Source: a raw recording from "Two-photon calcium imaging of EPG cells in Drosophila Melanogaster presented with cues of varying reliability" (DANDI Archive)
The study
The authors image EPG neurons, the head-direction (compass) cells of the Drosophila central complex, in head-fixed flies walking on an air-supported ball with visual and/or wind cues. They ask how cue reliability shapes the head-direction signal and how cues are combined and learned.

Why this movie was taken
It is one of many recordings, not chosen for its content. Adult female, fly 30, 60D05/GCaMP7f; GCaMP7f brightens with calcium, a proxy for activity. A bright stripe rotates in open loop, regardless of the fly's turns; its speed, direction and position are not in the file. The protocerebral bridge runs across the frame; each half maps the full circle of directions. Top: fluorescence, mean of 12 planes, so depth is lost. Bottom: same view, rise above each pixel's 20th percentile, more smoothed; leftover brain movement also shows there. Two volumes averaged per frame, 138 frames, about 0.22 s apart, 0 to 29.88 s, the whole recording. Rigid in-plane motion correction (up to 6.0 raw px); bleaching not corrected; fixed contrast. View rotated 90 degrees, perhaps mirrored; scale not recorded. Ball heading, every 1 s to 27 s, drifts with reversals from 0 to about -320 degrees cumulative.

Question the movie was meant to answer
Where along the bridge is calcium signal seen while the stripe rotates, and does its position or brightness change over time or with the fly's turns?

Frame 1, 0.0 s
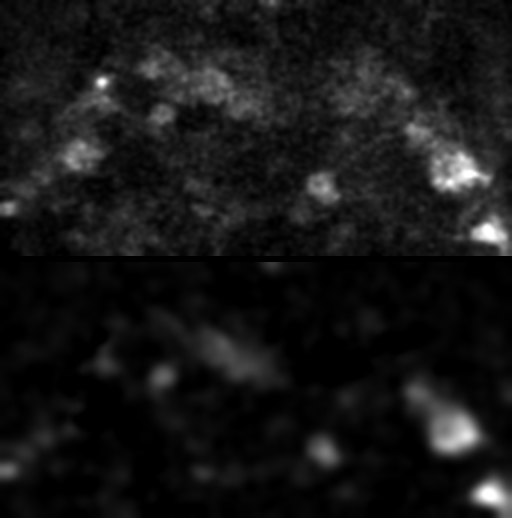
EPG neurons form the fly's compass. Each one has dendrites in a wedge of the ellipsoid body and sends an axon to one glomerulus of the protocerebral bridge, the arched structure here. In other studies, local excitation with broad inhibition keeps one bump of activity on the ellipsoid body ring. Because the wedges project to both halves of the bridge, that bump appears here as two, one per half. Self-motion signals rotate it as the fly turns, while ring neurons carrying visual input anchor it to landmarks. An open-loop stripe sets these inputs against each other, since it moves regardless of the fly's steps, so the bump could follow the stripe, the fly's turning, or a compromise.

The compass already holds a localized state. GCaMP7f reports strongest calcium in the lateral part of one half, with a smaller adjoining patch toward the midline, while the opposite half shows a weaker rise in its medial glomeruli. This lateral-medial pairing is what the known wiring predicts for one heading, though the halves differ in brightness. The compact spots below the arch are probably cell bodies or neurites, and the bright patch beyond the lateral end is uncertain. One frame cannot show which cue sets this heading.

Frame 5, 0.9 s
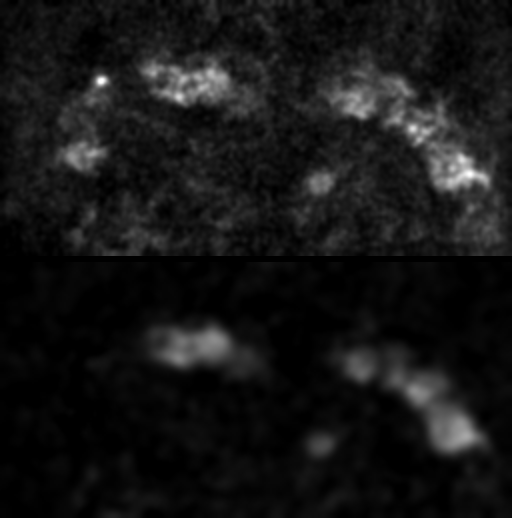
The compass bump is starting to move, and it shifts the same way along both halves of the bridge. In the half that was strongest laterally, the lateral glomeruli stay bright until about 0.7 s while their medial neighbour gains calcium. By 0.9 s they have dimmed, and glomeruli nearer the midline have switched on within about 0.2 s. In the other half, activity strengthens and moves away from the midline. This matched shift is what one rotating ellipsoid body bump should produce.

The first half is now active along much of its length, probably because newly recruited EPG neurons overlap with slowly decaying GCaMP7f signal in the earlier ones, though a truly broader bump is possible. Without the stripe's position, the cue driving this shift stays open.

The patch beyond the lateral end and one spot below the opposite half vanished together by 0.2 s, so they were probably a shift in imaged depth, not compass activity.

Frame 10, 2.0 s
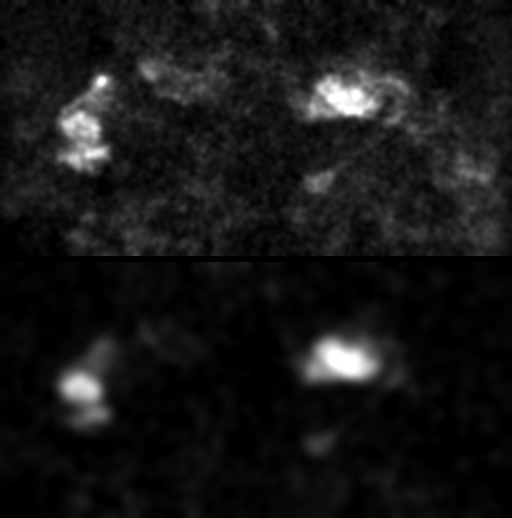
The compass bump completes a swing of roughly a third of a turn and then slows, without fully stopping. In the half that began laterally active, the outermost glomeruli were still the brightest at 0.9 s despite dimming. They fade almost to baseline by 1.3 s, followed by the intermediate ones, while medial glomeruli brighten sharply until 1.5 s. In the other half, medial activity fades as the lateral end switches on. From 1.5 to 2.0 s the medial patch looks steady, but in the other half calcium keeps creeping from the inner toward the outermost lateral glomerulus. The original lateral-medial pairing has now swapped sides, as one rotating ellipsoid body bump predicts.

The wide band collapses into compact patches as movement slows. This supports the idea that decaying GCaMP7f signal broadened it, although two competing bumps, with broad inhibition silencing the old one, could look similar. The patches are also brighter. Calcium may build up while the same EPG neurons stay active, but the medial group also has higher resting fluorescence than the intermediate glomeruli, so heavier labelling or better focus there probably contributes. The change of speed could reflect a turn or the stripe.

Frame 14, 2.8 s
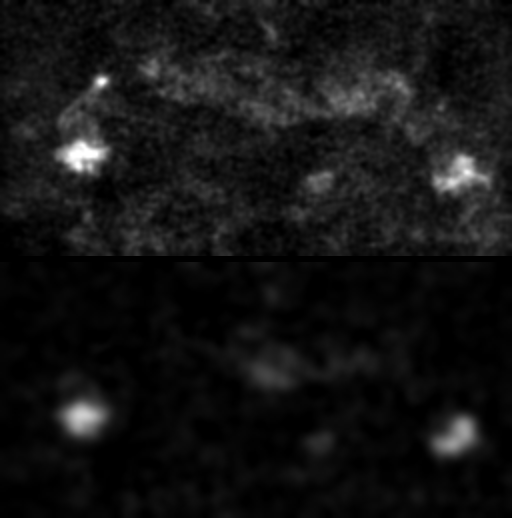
The compass bump speeds up again in the same direction and reaches the seam where the ring's map wraps around on the bridge. By 2.2 s the outermost glomerulus of one half has nearly caught up with its neighbour, while the opposite half's medial patch is only slightly dimmer. By 2.4 s that outermost glomerulus has overtaken, and in the opposite half the strong medial patch collapses while weak calcium spreads to the midline. That half's lateral end then lights up and strengthens through 2.8 s, leaving the glomeruli between almost dark.

The lateral patch therefore did not travel along the bridge. EPG wiring explains this: at the seam, wedges side by side on the ellipsoid body project to opposite ends of each half, so one smoothly moving bump leaves medially and reappears laterally. Two lit lateral ends plus weak midline activity fit a bump straddling that seam. The midline is probably faint because little labelled EPG tissue is imaged there, since its resting fluorescence is also about half that of the neighbouring medial glomeruli; weaker drive remains possible. Stripe and turning remain indistinguishable as causes.

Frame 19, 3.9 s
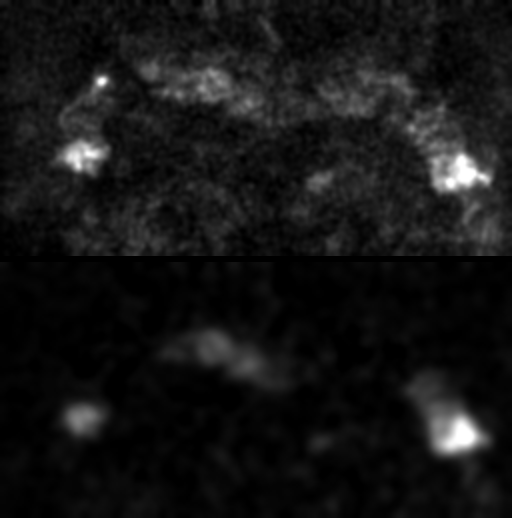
The compass bump moves past the seam and keeps rotating in the same direction, but more slowly. In the half whose lateral end had just switched on, that outer glomerulus brightens strongly until about 3.5 s, then calcium spreads toward the midline into its neighbours by 3.7-3.9 s. In the opposite half, the lateral glomerulus dims until about 3.5 s as the faint midline patch moves outward into intermediate glomeruli. These matched shifts support the earlier reading of one bump wrapping around the ring.

The bump advances mainly at its leading edge. The dimmer lateral end, already left behind, does not just stop fading: it regains over half of its lost brightness between 3.5 and 3.9 s. Decaying GCaMP7f signal cannot produce that rise, so some EPG neurons away from the bump's peak are probably firing again, although a slight change of imaged depth there is possible. The strong lateral patch far outshines its medial partner, which could reflect uneven labelling or a real difference in drive between the halves. Whether the stripe or a turn slowed the rotation is unresolved.

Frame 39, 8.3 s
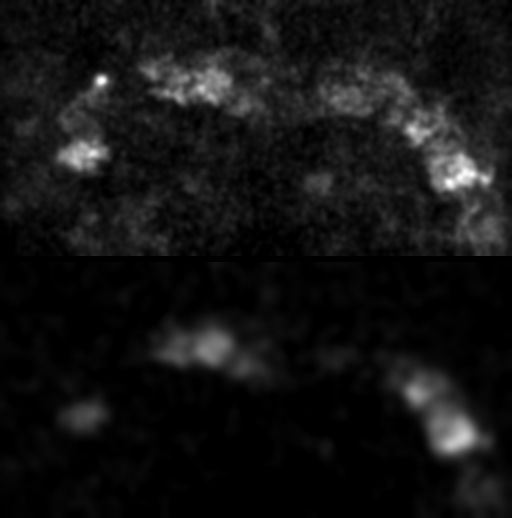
The compass completes another full turn in the same direction and starts the next. In the half that was brightest laterally, calcium spreads weakly along the glomeruli by 4.6 s, then gathers in the medial group by 5.5 s. The other half's activity moves out to its lateral end. By 6.8 s both lateral ends and a faint midline patch mark the seam crossing seen at 2.8 s, and by 8.3 s the bump is back near its starting position.

Each revolution therefore takes about 4 s, roughly two in 8 s. The ball had turned less than half a turn by then, with reversals, so the rotating stripe, acting through visual ring neurons, is now the likelier driver. Its unrecorded position prevents proof. The bump again dims and broadens at 4.4-4.6 s, then brightens at 5.5-5.9 s. The medial patch appears to linger, but the other half's activity keeps shifting from inner to outer lateral glomeruli, so the bump is still moving. The lateral glomeruli stay lit about as long around 7-8 s, so this heading holds no special pause.

The patch beyond the lateral end returns faintly, peaking about half a second after the lateral glomeruli. It is round, detached and linked to the bridge by thin processes, so it is probably an EPG cell body out of focus. Depth change explains its brightness at 0.0 s, and compass activity its later return.

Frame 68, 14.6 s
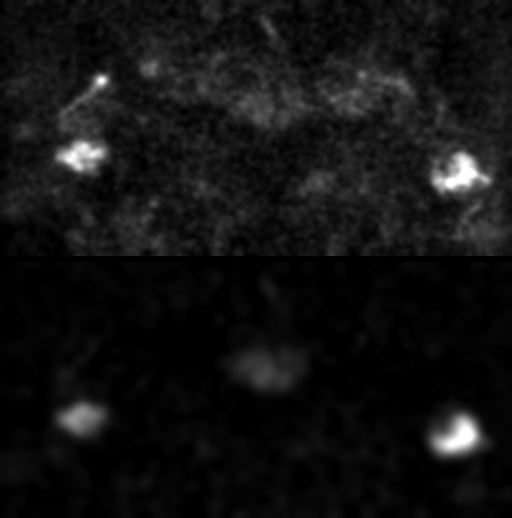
The compass keeps rotating in the same direction at a steady average rate, but once its bump jumps instead of travelling. EPG activity straddles the seam again at 10.7 and 14.6 s, after the crossings near 2.8 and 6.8 s, so each turn still takes about 3.9 s. The ball's net heading changed by only about 100 degrees from 8 to 15 s, which further favours the rotating stripe over self-motion, probably through ring neuron input.

Until 12.0 s the bump sits at the lateral end of one half and the medial glomeruli of the other. From 11.6 s the far lateral end also brightens, well away from that bump. At 12.2 s both old and new sites are lit with only weak calcium between, and activity has almost no single peak around the ring. By 12.6 s it has re-formed about half a turn ahead. At 12.9 s the intermediate glomeruli of both halves briefly brighten again, as if the bump stepped back, before it moves on by 13.1 s. This looks like a new bump outcompeting the old one, with mutual inhibition holding activity down during the switch. Fast rotation blurred by GCaMP7f decay would not predict dimming of the glomeruli between. What triggered it is not recorded.

The patch beyond the lateral end faintly recurs around 11.8 s, further linking it to compass phase.

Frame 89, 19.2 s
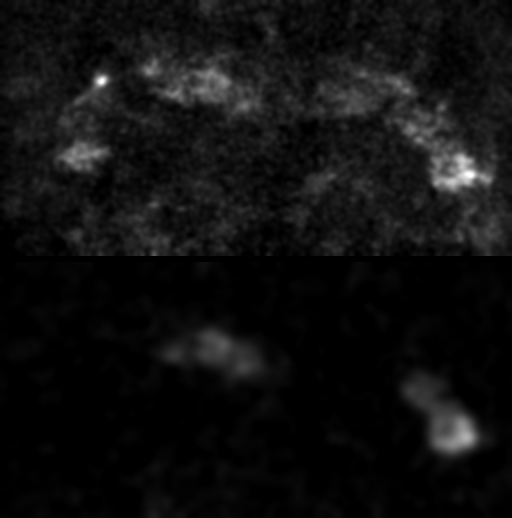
The compass completes another turn in the same direction and at nearly the same pace, but the EPG population is less active at the end of this interval. Activity straddles the seam at 14.6 s and again by about 18.3 s. The pattern at 19.2 s resembles that at 3.9 s, about four turns earlier, so the period remains near 3.8-3.9 s, as expected if the rotating stripe sets the pace.

This time the bump travels smoothly. Around 16.1-16.6 s activity passes through the lateral, intermediate and medial glomeruli of one half in turn, and the medial group is bright at 17.0 s and still lit at 17.7 s. On the next pass, however, that half's lateral glomeruli reach only about half their earlier rise at 18.8-19.2 s, and the other half's medial partner also weakens. Resting fluorescence along most of the bridge changes little and the tissue stays in place, so bleaching or a focus shift alone is unlikely. The ball, which had turned briskly until 17 s, was almost still from 17 to 19 s. In other work EPG bump amplitude varies with turning speed [PMC5440168], so reduced self-motion drive is a plausible cause; weaker visual drive is another, and one pass cannot decide.

The patch beyond the lateral end is clear at 15.3 s but barely rises at 19.2 s, so it follows the strength of lateral activity as well as phase.

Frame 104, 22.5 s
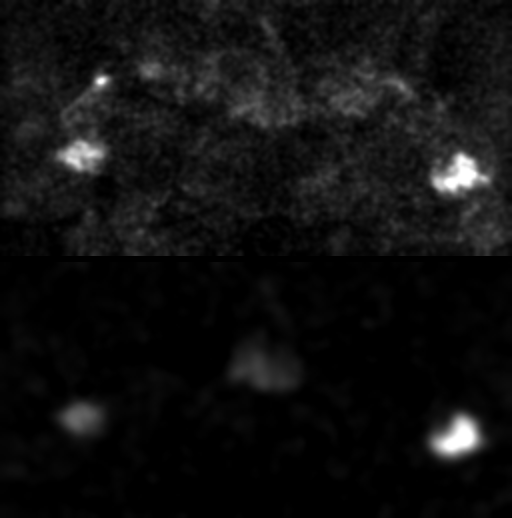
The compass completes most of another turn in the same direction, first weakly and haltingly, then with strong activity again. EPG activity straddles the seam again by about 22.3 s, some 4.0 s after the crossing near 18.3 s. Crossings since 2.8 s average about 3.9 s apart, still consistent with pacing by the rotating stripe.

At 19.6 s weak calcium links the lateral, intermediate and medial glomeruli of one half, so here the bump sweeps through rather than jumping as at 12.2 s. From 20.3 to 20.7 s it almost stalls: medial and intermediate glomeruli stay dim together and the bump even slips back slightly. The medial group brightens only from 20.9 s, peaks at 21.2 s and stays bright to 21.4 s, while activity in the other half moves to its lateral end.

That medial group fades by 21.8 s, and the same half's lateral end is intensely active by 22.5 s. The weakness from 18.3 to 20.7 s was therefore temporary and crossed several headings, which argues against bleaching or faulty labelling of one glomerulus. The ball stayed almost still from 17 to 22 s, so low turning probably contributed. Recovery began about a second before the ball turned again, so turning is unlikely to be the whole cause.

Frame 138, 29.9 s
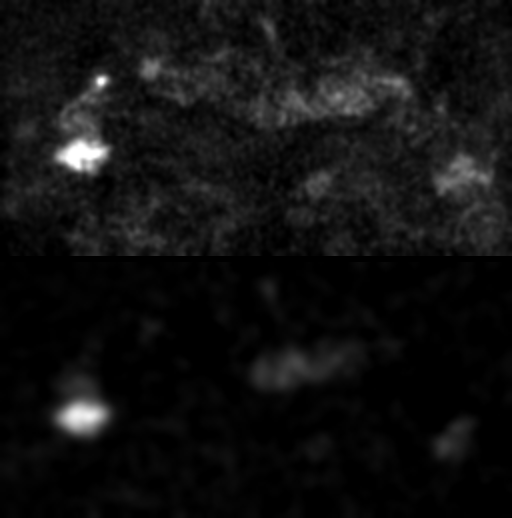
The EPG bump keeps rotating in the same direction to the end of the recording, apart from one brief step back. It crosses the seam near 26.2 s, and by 29.9 s it is back at the phase seen at 26.0 s, just short of the next crossing. Six turns since 2.8 s average about 3.9 s each. The ball turned less than once through 27 s, so self-motion alone cannot explain this rotation; the stripe is the likely pacemaker, though its position is not recorded.

At 25.3-25.5 s the intermediate glomeruli of both halves brighten again behind the bump, so it slips back by some 20 degrees before moving on. From 27.0 to 28.4 s, activity passes inward through a chain of neighbouring glomeruli in one half, while the other half's activity moves outward. This is a travelling bump, unlike the jump at 12.2 s.

One lateral end is weaker at 26.4-26.8 s than at 22.5-23.6 s, while the opposite one is stronger at 29.9 s than at 26.0 s. Bump strength therefore varies between passes. The strong pass came with and just after a turn of about 70 degrees at 22-23 s, and the weak one while the ball was almost still from 25 to 27 s, as in the weak stretch around 20 s. Turning may therefore raise EPG activity even though it does not pace the bump.

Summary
EPG neurons hold heading as one bump of activity on the ellipsoid body ring, and their axons copy it into both halves of the protocerebral bridge. GCaMP7f reports two matched patches that move in the same direction along the two halves. At 0.0 s one half is active laterally and the other medially; by 2.0 s this pairing has swapped. The bump then circles in one direction, apart from brief backward slips near 12.9, 20.3 and 25.5 s. It crosses the map's seam at about 2.8 s, lighting both lateral ends and weakly the midline, and recrosses it about every 3.9 s. Most passes travel through neighbouring glomeruli, but near 12.2 s the bump jumps about half a turn. Activity weakens around 18-21 s, while the ball is almost still, then recovers. The ball turned less than once in 27 s, so self-motion cannot pace nearly eight turns. The stripe, probably acting through ring neurons, is the likely driver. In another open-loop recording of this fly, the ball drifted the same way but the bump mostly circled oppositely at about 1.9 s per turn, and two other flies show a 3.8 s rhythm despite different turning. In other work, recurrent excitation and broad inhibition keep such a bump single.

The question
Calcium signal appears along both halves, usually as paired patches one half-map apart (2.0 s), as broader bands in transit (8.3, 19.2 s), or at both lateral ends plus the midline at the seam (22.5 s). Position changes clearly and cyclically, averaging about 93 degrees per second. The ball's net drift was only about 12 degrees per second, with reversals, and its turns do not predict the bump's speed. Brightness does change: it falls by roughly 30 percent from the first full turn to the last, perhaps partly from bleaching or adaptation, and dips further near 18-21 s. After allowing for phase and this trend, strength rises modestly with the fly's turning in the same or preceding second. The movie therefore answers where and when clearly, but the cause only partly. Without stripe position, tracking and offset cannot be measured.

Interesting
1. At 12.2 s the old and new sites are lit together, the glomeruli between dim, and activity re-forms half a turn ahead, then steps back before moving on. This suggests that two bumps compete and one wins. Confidence is moderate, from one event. The apparent pauses elsewhere are weaker evidence, since lateral and medial groups stay lit for similar times and differ in resting brightness. Test with stripe position, faster imaging and several stripe speeds.

2. The weakening spans different headings and coincides with little turning (17-22 s, and again 25-27 s). In other work EPG bump amplitude varies with turning speed [PMC5440168], so the stripe may set where the bump is while self-motion sets how strong it is. Two other flies also dimmed when still, but the second recording of this fly showed no clear relation, and recovery here began before turning resumed. Confidence is low to moderate. Test with finely sampled walking and a calcium-independent reference fluorophore.

3. A patch beyond one lateral end recurs about 0.4 s after the lateral glomeruli peak. Its round, detached form with thin processes suggests an EPG cell body out of focus, with slower calcium. Glomerulus 9, supplied by EPGt neurons [PMC9477501], is less likely because the patch is separate from the bridge. Confidence is low to moderate. Test with anatomical labelling and plane-by-plane imaging.

